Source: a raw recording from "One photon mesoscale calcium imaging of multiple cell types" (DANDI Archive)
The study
The collection holds one-photon widefield imaging of the dorsal cortex of mice expressing GCaMP6 in one class of neuron: excitatory cells (awake or anaesthetized), or PV, SOM or VIP inhibitory interneurons (awake). It was made so that cortex-wide activity can be compared across brain states and cell types.

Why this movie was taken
It is one recording of many, an awake mouse with GCaMP6 in VIP interneurons. No stimulus or behaviour is recorded, and it may be uneventful. Both hemispheres are seen from above, nose up; the picture may be mirrored. Left: fluorescence at 470 nm excitation, vessels dark. Right: 470 nm dF/F minus 395 nm (largely calcium-insensitive) dF/F, each against the pixel's median in this clip; brighter is more calcium, from -2.7% (black) to +8.9% (white). The signal is pooled; single cells are not resolved. Vessel-shaped changes and flicker outside the brain are residual blood or movement signals. Each wavelength was taken at 10 Hz; three raw frames are averaged per movie frame (0.3 s), 200 frames, 0 to 59.7 s. The right panel is lightly smoothed, with dim and saturated pixels damped. No motion or bleaching correction. Scale not reliably recorded.

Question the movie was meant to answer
Does VIP interneuron calcium change across the dorsal cortex of an awake mouse, and if so where, when and how similarly in the two hemispheres?

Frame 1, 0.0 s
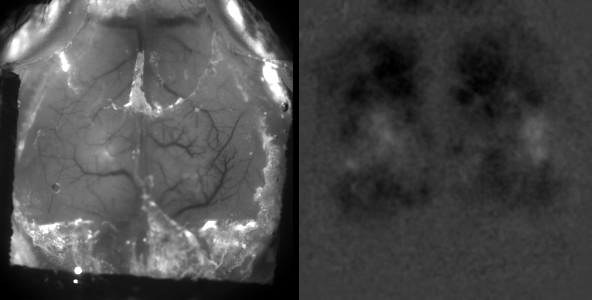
VIP interneurons, a sparse inhibitory class concentrated in the upper cortical layers, carry GCaMP6 here, so a brighter signal reports higher calcium pooled over many of their cell bodies and processes. In other work these cells mainly inhibit SOM interneurons, and often release pyramidal cells from inhibition. They are driven by long-range cortical input and by cholinergic and other arousal signals, and their activity commonly rises with locomotion or whisking. The window spans both hemispheres, from frontal and motor cortex near the nose through somatosensory areas to visual and retrosplenial cortex, with surface vessels supplying the tissue. The recording asks whether VIP activity rises across all of this together or area by area, and how well the two sides match.

At the start the VIP network is mostly quiet, but unevenly so. Frontal-motor cortex on both sides lies clearly below its own median, as does posterior, probably visual, cortex more weakly. A mid-lateral patch in each hemisphere, probably somatosensory, sits modestly above it. The paired layout suggests bilaterally coordinated activity, though the two patches differ in position and shape. Low values mean less calcium than is typical for this clip, not silence, and incompletely removed blood signal could contribute. The animal's behaviour is unknown.

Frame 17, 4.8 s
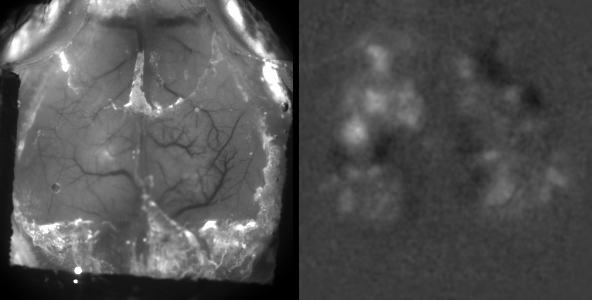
VIP interneurons move from frontal quiet to patchy activation, area by area rather than in one cortex-wide rise. Within the first 1.5 s, modest calcium rises come and go in mid and posterior cortex, first mainly in one hemisphere, then in somatosensory-like patches of the other, while frontal cortex stays low. By 3.3 s that second hemisphere activates a compact frontal, probably motor, patch, which peaks near 3.9 s as the patches behind it strengthen. Its partner keeps an oblique fronto-lateral band of low calcium that shrinks only later, yet it leads in posterior, probably visual, cortex: calcium there rises by 4.2 s to about 2%, while the other side follows at 4.5 s and reaches only about 1%.

So the bilateral coordination I suggested at the start holds only loosely: the posterior rise is shared but staggered and unequal, the frontal one strongly one-sided, and the two favour opposite hemispheres. Uniform arousal drive alone would not predict this; local or long-range cortical input probably adds to it, perhaps with movement. The compact patches do not trace vessels, favouring calcium, though residual blood signal remains possible.

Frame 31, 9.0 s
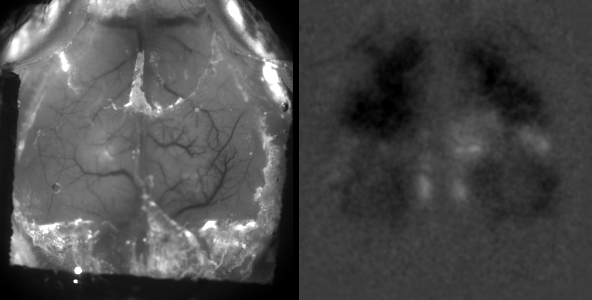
VIP interneurons pass from patchy, one-sided activity through a brief two-sided surge into a shared low-calcium state. The leading hemisphere's frontal patch fades by 5.4 s, while its somatosensory-like patches persist and reorganize into an oblique band at 6.3 s. By 6.9 s mid-cortex is raised on both sides. At 7.2-7.5 s lateral, probably somatosensory, patches peak together, larger on the leading side (about 5.5% against 4%), with paired medial frontal spots. Within about a second most of this has faded, and by 9.0 s frontal-motor cortex is low on both sides and visual cortex weakly so. Small paired foci beside the midline, probably retrosplenial, remain, and a medial parietal-like patch newly rises in the hemisphere opposite the leading side.

Bilateral matching is thus state-dependent, tighter in the surge than at 4.8 s, when the two sides' maps were uncorrelated. Callosal or common thalamic or neuromodulatory input could synchronize the sides, and its withdrawal could lower calcium. The frontal low is secure only on the leading side: on the other, fluorescence hardly falls before the blood correction, so much of that dip may be blood signal. The parietal patch rises in the uncorrected signal too, favouring calcium.

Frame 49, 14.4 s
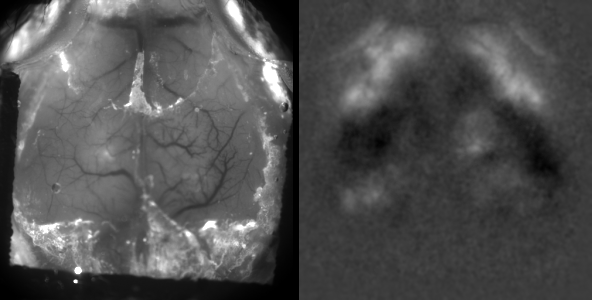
VIP interneurons leave the shared frontal quiet through patchy, alternating activity, then enter a strongly two-sided frontal activation. The medial parietal-like patch grows to about 3.5% by 9.3-9.6 s, and by 9.9 s medial frontal calcium recovers on both sides. At 10.8 s the opposite hemisphere dominates, with an elongated, probably somatosensory-motor patch that fades by 12.6 s. At 12.9 s a compact posterior, probably visual, patch switches on within 0.3 s on the parietal-patch side, reaching nearly 5% while its mirror area barely rises, then decays over about 1.5 s.

As it fades, paired fronto-lateral bands come up at 14.1-14.4 s while lateral, probably somatosensory, cortex behind them is low on both sides. This sharp opposition argues against uniform arousal drive and suggests area-specific input shared across the hemispheres, perhaps with orofacial movement or a change of state; no behaviour was recorded to test that. Fine lines along the anterior margins hint at movement or blood signal, so part of the bands' amplitude may not be calcium. A weak posterior patch now lies opposite the parietal one, so matching is regional as well as state-dependent.

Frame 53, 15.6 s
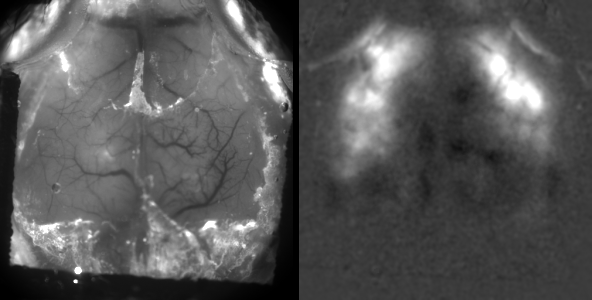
VIP interneurons in frontal-motor cortex turn a moderate two-sided activation into a much stronger one that spreads back into lateral, probably somatosensory, cortex. First the posterior and parietal patches fade (14.7-15.0 s) and the frontal bands dim slightly. By 15.3 s the low lateral zone behind one band has recovered and begins to rise. Then, within 0.3 s, both bands jump from about 4% to near the top of the range. The hemisphere that recovered first is activated much farther back, while medial cortex stays low.

The frontal-lateral opposition at 14.4 s was therefore brief, and lateral cortex joins late. A burst of shared drive, perhaps with orofacial movement or arousal, probably recruits both areas. So abrupt a jump is faster than typical blood-volume responses. The stronger lines at the anterior margins suggest slight movement, but the view shifts far too little to account for a rise across such broad bands.

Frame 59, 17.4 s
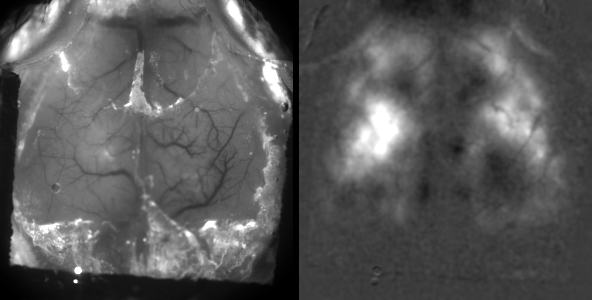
VIP interneurons shift their strongest activity from frontal-motor back into lateral, probably somatosensory, cortex, and the two hemispheres then diverge. By 15.9 s the frontal bands peak and lateral calcium has risen on both sides. The frontal signal then falls over about 1.5 s, a pace that GCaMP decay after the drive weakens could partly explain.

Lateral cortex outlasts it. In the hemisphere that was activated farther back at 15.6 s, the lateral patch dims slightly, then intensifies again at 17.1-17.4 s into a compact focus near the top of the range. Its partner reaches a plateau of roughly 5-7% with the frontal burst and holds most of it to 17.1 s, but does not intensify again. A rise against a frontal fall cannot be slow decay, and it is present before the blood correction, so this focus probably receives renewed local, thalamic or callosal input, perhaps sensory feedback from movement. Shared drive thus explains the onset better than this late phase.

Dark vessel branches sharpen within the weaker patch, and the vessel region near the nose darkens. A delayed blood response or movement probably contributes, and may exaggerate the asymmetry.

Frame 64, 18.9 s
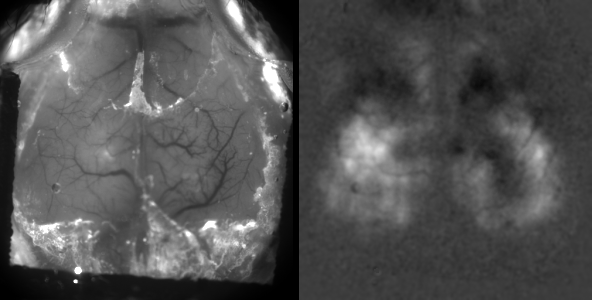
VIP interneurons carry the activation on from lateral into posterior, probably visual, cortex on both sides while frontal-motor cortex falls quiet. The strong lateral, probably somatosensory, focus broadens to a maximum around 17.7-18.0 s, just as posterior calcium rises within about 0.6 s in both hemispheres. The focus then fades, but posterior calcium largely holds to 18.9 s. Frontal calcium shrinks to a medial strip, clearest on the focus side, and by 18.6-18.9 s frontal-motor cortex lies at or below its median on both sides.

On the focus side the burst has thus peaked in frontal, then lateral, then posterior cortex over roughly 2-3 s. The partner's lateral cortex peaked nearer the frontal burst, so only the posterior stage is clearly shared. Cortico-cortical relay or staggered thalamic and neuromodulatory input could produce this order; lingering GCaMP decay alone cannot explain the new posterior rise.

The sides realign in timing, but not in pattern: the weaker hemisphere forms an arc around a low core near large vessel branches. The calcium-insensitive reference drops by 2-3% in lateral cortex at 18.3 s, a delayed blood-volume response, so late amplitudes and the low core rest partly on the blood correction.

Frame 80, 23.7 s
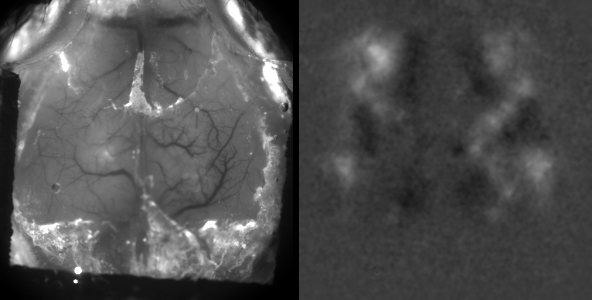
VIP interneurons wind down the burst over about 3 s, then re-engage frontal-motor cortex on both sides. The lateral focus weakens and shifts backward by 20.4 s, and by 21.3 s only modest posterolateral, perhaps lateral visual, patches remain as frontal calcium recovers. Paired medial frontal spots stand out at 21.6-22.2 s, while parietal-posterior cortex opposite the former focus dips, deepest along a vessel at 21.9 s. The posterolateral patch on that same side, nearly gone by 21.9 s, then brightens into a compact spot of almost 5% at 22.8 s, a rise that lingering GCaMP decay cannot explain.

By 23.7 s fronto-lateral bands are raised on both sides, more strongly on the former-focus side, with low medial frontal and lateral, probably somatosensory, zones beside and behind them. This resembles 14.4 s, so the frontal-lateral opposition recurs, probably through shared input to matching areas, perhaps with orofacial movement. It is not an exact repeat: posterolateral foci persist on both sides, and only one hemisphere has an oblique mid-cortical band. The parietal dip is present before the blood correction, which removes only part of it, so withdrawn drive and blood volume probably both contribute.

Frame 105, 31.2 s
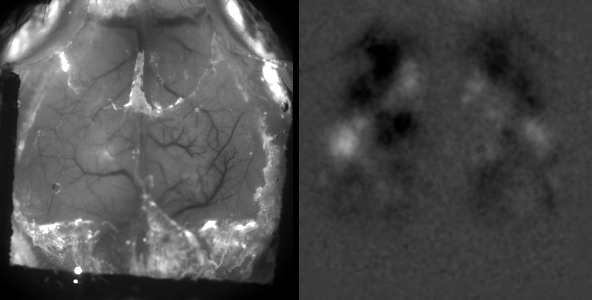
VIP interneurons build a second two-sided frontal activation, fall into a broad low-calcium state, then reverse the frontal pattern of 23.7 s. The fronto-lateral bands first dim as posterior, probably visual, calcium rises on both sides to about 2% (24.3-24.6 s), then rebuild by 24.9-25.2 s as posterior cortex falls. The former-focus side's band is largest at 26.1 s, when its partner has already weakened. By 27.6 s both have mostly faded and mid and posterior cortex are low on both sides, apart from a lateral focus opposite the former-focus side. Unlike in the earlier burst, posterior cortex here precedes the main frontal rise.

Posterior patches lead again at 28.2-28.5 s, and at 28.8 s medial frontal strips and lateral foci are raised as bilateral pairs, then largely fade by 30.0 s. By 31.2 s fronto-lateral cortex is strongly low while medial frontal and lateral, probably somatosensory, cortex is raised, the lateral focus stronger on the former-focus side. Probably two groups of areas receive differently timed, bilaterally shared inputs. Blood-volume change contributes to the vessel-shaped parietal dip, where the calcium-insensitive reference falls too, but hardly explains the rapid, compact rises.

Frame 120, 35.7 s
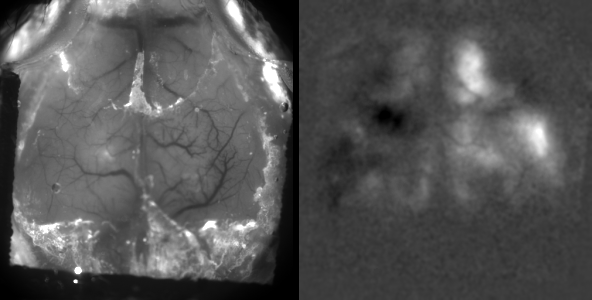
VIP interneurons flip back to two-sided frontal activation, then switch to a strong activation of mainly one hemisphere. The medial frontal and lateral pairs persist to 31.8 s. By 32.7 s the fronto-lateral bands are raised on both sides and lateral, probably somatosensory, cortex is low. That opposition, now seen a third time, is closely matched and deepens by 33.6 s, when posterior, probably visual, patches rise, more strongly opposite the former-focus side. It weakens by 34.2 s.

The sides then part. A far-lateral focus appears opposite the former-focus side by 34.8 s, while its counterpart area stays low. Within another 0.9 s, that same hemisphere gains intense medial frontal and lateral patches with moderate parietal activity between them; the other shows only weak medial frontal and posterior rises. Linked motor and sensory areas within one hemisphere are probably co-driven, perhaps by a one-sided movement or touch, with little callosal spread. Thin vessel lines crossing the active patches suggest some blood or movement signal, but hardly explain such broad rises.

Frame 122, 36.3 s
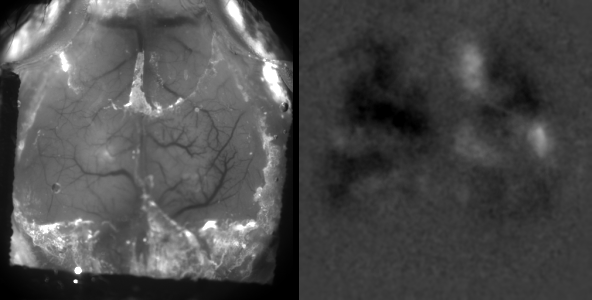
VIP interneurons lose the one-sided activation within 0.6 s, while fronto-lateral cortex falls into low calcium on both sides. In the active hemisphere the medial frontal and lateral, probably somatosensory, patches dim and shrink in place, leaving small cores, and the parietal activity between them weakens. Neither patch spreads or crosses the midline, so the drive was probably brief, with GCaMP decay setting part of the fading.

The lows have two origins. In the barely activated hemisphere, mid-hemisphere cortex had already lain about 2% or more below its median since before the burst, and simply stays low. Fronto-lateral cortex on both sides, near its median or only slightly low at 35.7 s, newly drops by roughly 1.5-2%; decay from the burst cannot explain this, because those areas were not raised. The new dips are just as deep before the blood correction and the reference barely changes there, so withdrawn shared input, or active inhibition of VIP cells, fits better than blood volume. Low fronto-lateral with raised medial frontal and lateral calcium resembles 31.2 s, but here the raised part is one-sided. The sides thus share the fall more than the rise. A thin line between the fading patches suggests some residual vessel or movement signal.

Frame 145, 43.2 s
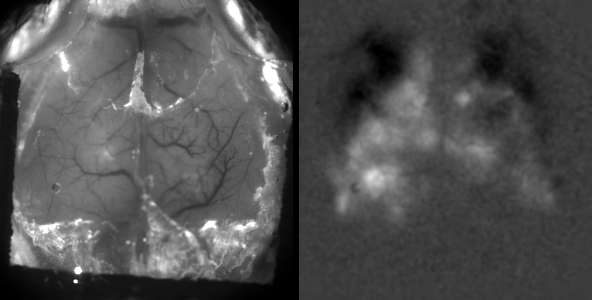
VIP interneurons stay in a low-calcium state for about 3 s, recover patchily, then switch their strongest activity to the opposite hemisphere. By 37.5 s the low zone broadens, most in the barely activated hemisphere. In the other, parietal calcium has fallen to its median by 37.2 s, then surges to about 3.5% at 37.8-38.1 s with small midline foci on both sides, so some areas are driven through the low state. Thin vessel-like streaks lateral to this patch suggest some movement or blood signal. By 39.6 s an anterolateral rim rises on the low side, and by 40.8-42.0 s the deficit has shrunk to oblique lateral bands on both sides.

Posterior calcium on that side rises first, by 42.3 s, as fronto-lateral cortex dips again in a closely matched pair. By 43.2 s activity extends from medial frontal through somatosensory-like to posterior, probably visual, cortex, where a compact focus peaks. The other hemisphere gains only a small medial frontal spot and modest parietal and posterolateral patches. The two maps are nevertheless similar in layout: shared input probably sets the areal pattern, while more local or one-sided drive sets its strength. The reversal shows that neither hemisphere is simply the more responsive, so a fixed labelling difference cannot explain the asymmetry.

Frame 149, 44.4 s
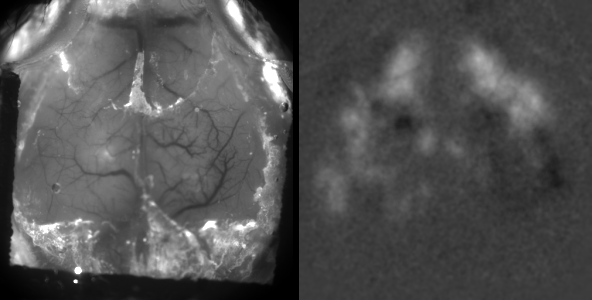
VIP interneurons switch from posterior, one-sided activity back to two-sided frontal activation within about 0.9 s. In the previously dominant hemisphere, the compact posterior, probably visual, focus fades steadily while the medial frontal patch strengthens by 43.8 s and extends forward. In the other, a small spot appears first at the lateral end of the frontal band at 43.5-43.8 s, and the band then fills in toward the nose by 44.1 s. Both sides thus recruit frontal cortex roughly back to front, unlike the burst after 15 s, which passed from frontal to posterior cortex, so activity has no single fixed route.

The frontal calcium rises above its median rather than merely recovering from the dip, which suggests new shared input, perhaps linked to movement or arousal. Matching remains loose: one side has a compact medial patch plus fading lateral activity, the other a long oblique band with low cortex behind it. Small paired midline foci persist. A thin line crossing the medial patch suggests some residual vessel signal.

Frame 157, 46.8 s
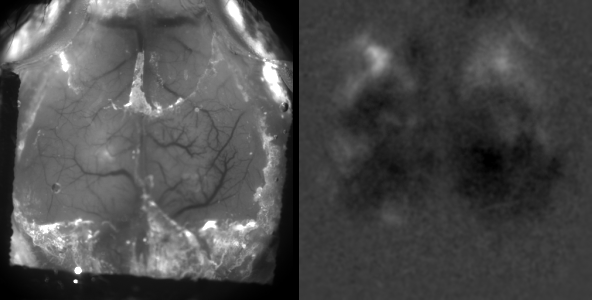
VIP interneurons split the two-sided frontal activation into medial frontal and lateral, probably somatosensory, patches, then swing within about a second to anterior fronto-lateral activity over a low mid and posterior cortex. By 45.3 s the oblique band opposite the former-focus side has broken in two as its middle dims, while the other hemisphere shows a similar but weaker pair around low cortex. The sides then diverge: by 45.6 s the former band's patches peak as their counterparts fade, although medial parietal patches rise on both sides. This resembles 31.2 s and again suggests a shared areal pattern with side-specific strength.

Everything dims by 45.9 s. By 46.5 s fronto-lateral calcium has risen on the former-focus side, where it had just been low, so new input, not decay, drives the switch; its compact focus still brightens at 46.8 s as the partner patch fades. The broad posterior dip, deepest near large vessels, probably combines withdrawn drive with delayed blood-volume change.

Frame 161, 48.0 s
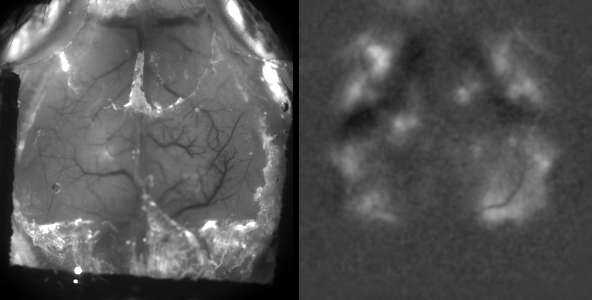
VIP interneurons build the anterior activity into another frontal-lateral opposition, then bring posterior cortex in on both sides. The former-focus side's fronto-lateral focus lengthens into a band, while its partner, fading at 46.8 s, regains strength and forms a matching band by 47.4 s. Lateral, probably somatosensory, strips behind both stay low. This layout, seen at 14.4, 23.7 and 32.7 s, again suggests shared areal input, perhaps with orofacial movement.

Posterior, probably visual, calcium rises later. Opposite the former-focus side, the deep low zone shrinks to a parietal core; a posterior focus appears at 47.7 s and within 0.3 s widens into a posterolateral arc, as weaker patches rise on the other side. Paired but offset medial spots brighten too. So rapid a reversal favours new neural drive over blood recovery alone. The bands persist, so activity adds areas rather than moving as a single wave. The large vessel crossing the arc stays dark, probably masking underlying GCaMP, with some blood-volume signal possible.

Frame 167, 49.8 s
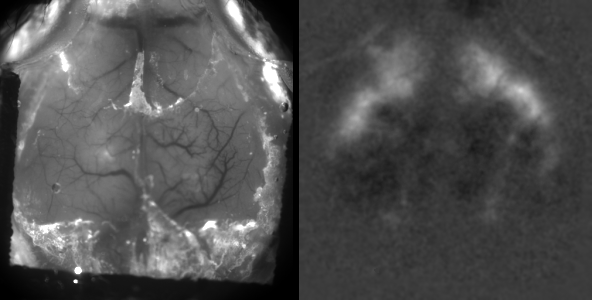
VIP interneurons complete the posterior activation, let it collapse, then switch on a closely matched frontal-to-lateral band in both hemispheres. At 48.3 s posterior and medial frontal calcium strengthens on both sides, most opposite the former-focus side. It then fades, together with the older fronto-lateral bands, until little stays raised at 49.2 s.

The new bands appear within 0.3 s and strengthen by 49.8 s. They do not simply revive the old ones: much of each lies in the strip that had been low beside and behind its predecessor, most clearly on the former-focus side. That strip had lost most of its deficit by 49.2 s, so release from low drive probably gave way to new, bilaterally shared input to neighbouring motor-somatosensory territory, perhaps with movement or arousal. "Frontal activation" therefore covers at least two areal patterns.

Mid and posterior cortex sinks modestly low, through withdrawn drive or delayed blood-volume change. Faint lines beyond the anterior margins hint at movement, but hardly explain such broad, paired bands.

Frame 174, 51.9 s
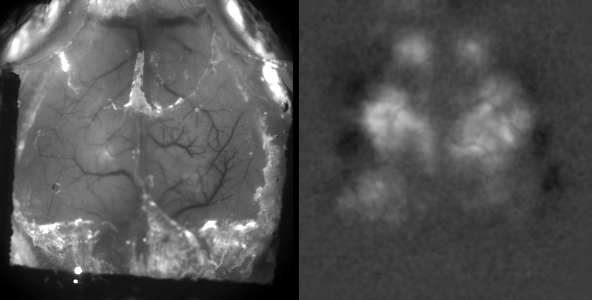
VIP interneurons let the matched bands collapse, then recruit medial frontal and mid-hemisphere, probably limb or trunk somatosensory, cortex strongly on both sides. The bands fade from 50.1 s to 51.0 s as weaker posterior, probably visual, patches emerge in both hemispheres. By 51.3 s paired medial frontal spots stand out, and one hemisphere's mid-hemisphere patch starts to rise. That patch reaches about 5% by 51.6 s while its partner is weaker, about 2%, and diffuse. Within another 0.3 s both are strong and broad, with the leading patch extending toward the midline.

This is a new layout, not that of 28.8, 31.2 or 45.3 s: the lateral foci raised then lay farther out, over cortex that is now near or below its median, and this mid-hemisphere cortex was then low on the leading side and near its median on the other. VIP activity can thus recruit neighbouring, probably different, somatosensory territory, here with closely matched sides. The lag could reflect callosal recruitment or unequal local drive. The leading patch expands over cortex that was low at 51.0 s, so new drive, not decay, produced it. Thin vessel lines in the partner patch suggest some blood or movement signal, but the rise is as large before the blood correction.

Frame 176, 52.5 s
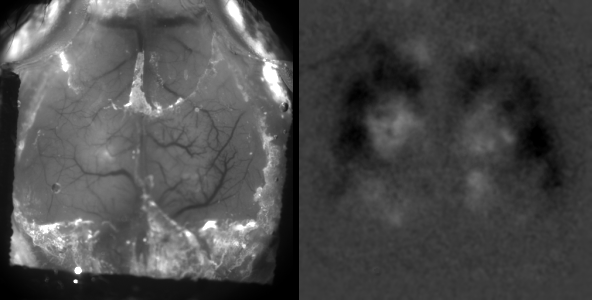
VIP interneurons lose the two-sided medial frontal and mid-hemisphere activation within 0.6 s, while a crescent of low calcium opens around it in both hemispheres. The medial frontal spots nearly vanish, and the mid-hemisphere, probably somatosensory, patches shrink in place to moderate cores, the leading side keeping the stronger one. GCaMP decay after a brief drive could explain much of this fading.

Decay cannot explain the crescents, which run from frontal-motor to far-lateral cortex and grow from the small far-lateral lows at 51.9 s. They even take over the front edge of the partner patch, which had just been raised. As at 36.3 s, lows open as activity collapses, but in a different layout, with rise and fall now both bilateral, again suggesting withdrawal of a shared input. The crescents are at least as deep before the blood correction, so blood-volume change is unlikely to create them; active inhibition of VIP cells is possible.

A compact posterior, perhaps medial visual, focus appears on the partner side at 52.2 s and is still raised, though weaker, at 52.5 s, so some areas still receive separate, one-sided drive.

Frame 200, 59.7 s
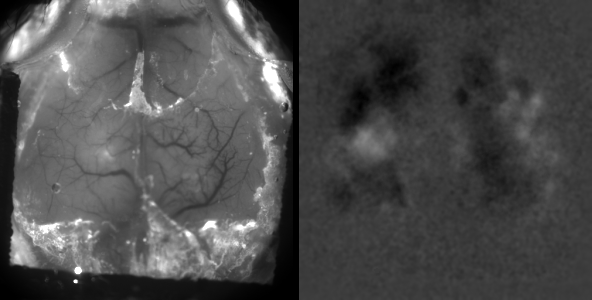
VIP interneurons re-engage far-frontal cortex on both sides, then shift activity back to mid-hemisphere, parietal and posterior cortex. By 53.7 s paired frontal patches lie ahead of oblique low bands. They then diverge: the leading side keeps a weaker one and gains a far-lateral focus at 54.9 s. The paired mid-hemisphere, probably somatosensory, patches of 51.9 s return weaker at 55.8-56.1 s, again stronger on the leading side.

At 57.0-57.3 s the partner side has a broad parietal-to-posterior, probably visual, activation while its counterpart rises only weakly and frontal cortex is low on both sides. At 58.5 s both sides share mid-hemisphere and posterior activity, the partner's as an arc reaching far-lateral cortex. This could be local spread or staggered input. By 59.7 s a lateral focus and a fronto-lateral strip remain on opposite sides, and the partner's former peak is low, perhaps through withdrawn drive or delayed blood-volume change near large vessels.

VIP calcium thus varies throughout: areal patterns often recur bilaterally, but their strength and timing frequently differ between sides. Without behavioural records, the drive remains unknown.

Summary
VIP interneurons pool long-range cortical, thalamic and neuromodulatory input and, in other work, often release pyramidal cells by inhibiting SOM cells. Here their calcium changed throughout the minute, area by area, within seconds or less. From partial quiet at 0 s, patchy activity led to the strongest burst: frontal-motor cortex peaked near 15.9 s, lateral, probably somatosensory, cortex peaked with it on one side but only at 17.4-18.0 s on the other, and posterior, probably visual, cortex rose at 18.0 s and held to 18.9 s. Later activity moved among at least three bilateral layouts: fronto-lateral bands over low lateral cortex (14.4, 23.7, 32.7, 47.7 s); medial frontal with far-lateral foci (28.8-31.2, 45.3 s); and medial frontal with mid-hemisphere patches (51.9 s, partly at 56.1 s). Activation became strongly one-sided at 35.7 s, then favoured the opposite hemisphere at 43.2 s. Activity ended weak and patchy at 59.7 s, with frontal cortex low. Probably shared inputs set the areal layout and side-specific drive adjusts its strength, while GCaMP decay slows the apparent falls.

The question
Largely answered for this clip. The VIP signal changes repeatedly, over fractions of a second to a few seconds, across frontal-motor, somatosensory-like, parietal and posterior cortex. Mirror-image points in the two hemispheres follow each other in time with a median correlation of about 0.7 and no lag at 0.3 s resolution, falling from about 0.9 in frontal to 0.5 in posterior cortex; time-shifted data give about 0. Moment by moment, the two maps match with a median of about 0.6, above 0.8 in the frontal burst (15.6 s) and the mid-hemisphere pair (51.9 s), but near or below zero at 4.8 and 35.4 s. Strength can differ when layout agrees (43.2 s). Most rises are also present in the uncorrected fluorescence, so they are not made by the blood correction. The movie does not settle what drives the changes, and some of the shared signal could still be blood or movement. Area names are estimates.

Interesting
1. Fronto-lateral bands repeatedly rise while lateral cortex behind them is low (14.4, 23.7, 32.7, 47.7 s). VIP cells there may receive opposed, behaviour-linked inputs. Recurrence: fairly sure, since the anterior maps of these moments correlate at about 0.5-0.8; cause: unsure. In two other VIP mice of the collection a more cortex-wide rise accounts for more of the variance, so this patchwork may not be typical. Test with face and body video and atlas registration.

2. Linked medial frontal and lateral patches activate in one hemisphere at 35.7 s, and mainly the other is active at 43.2 s. One-sided movement or touch may co-drive motor and sensory VIP cells; in other work whisking lowers callosal activity and the correlation between the two barrel cortices [PMC8253780]. The reversal makes a fixed labelling difference unlikely. Moderately sure. Test by tracking each side's whiskers and limbs, trimming whiskers, or silencing callosal input.

3. Low-calcium zones open in cortex not raised by the activity that is collapsing (fronto-lateral at 36.3 s, the crescents at 52.5 s), so GCaMP decay from that activity cannot explain them. They are as deep before the blood correction, which favours withdrawn drive or inhibition of VIP cells; by contrast, one side of the frontal low at 9.0 s is almost absent without the correction. Moderately sure that the two are neural, unsure of the mechanism. Test with GFP control mice, a fuller haemodynamic correction, and two-photon imaging of VIP cells.

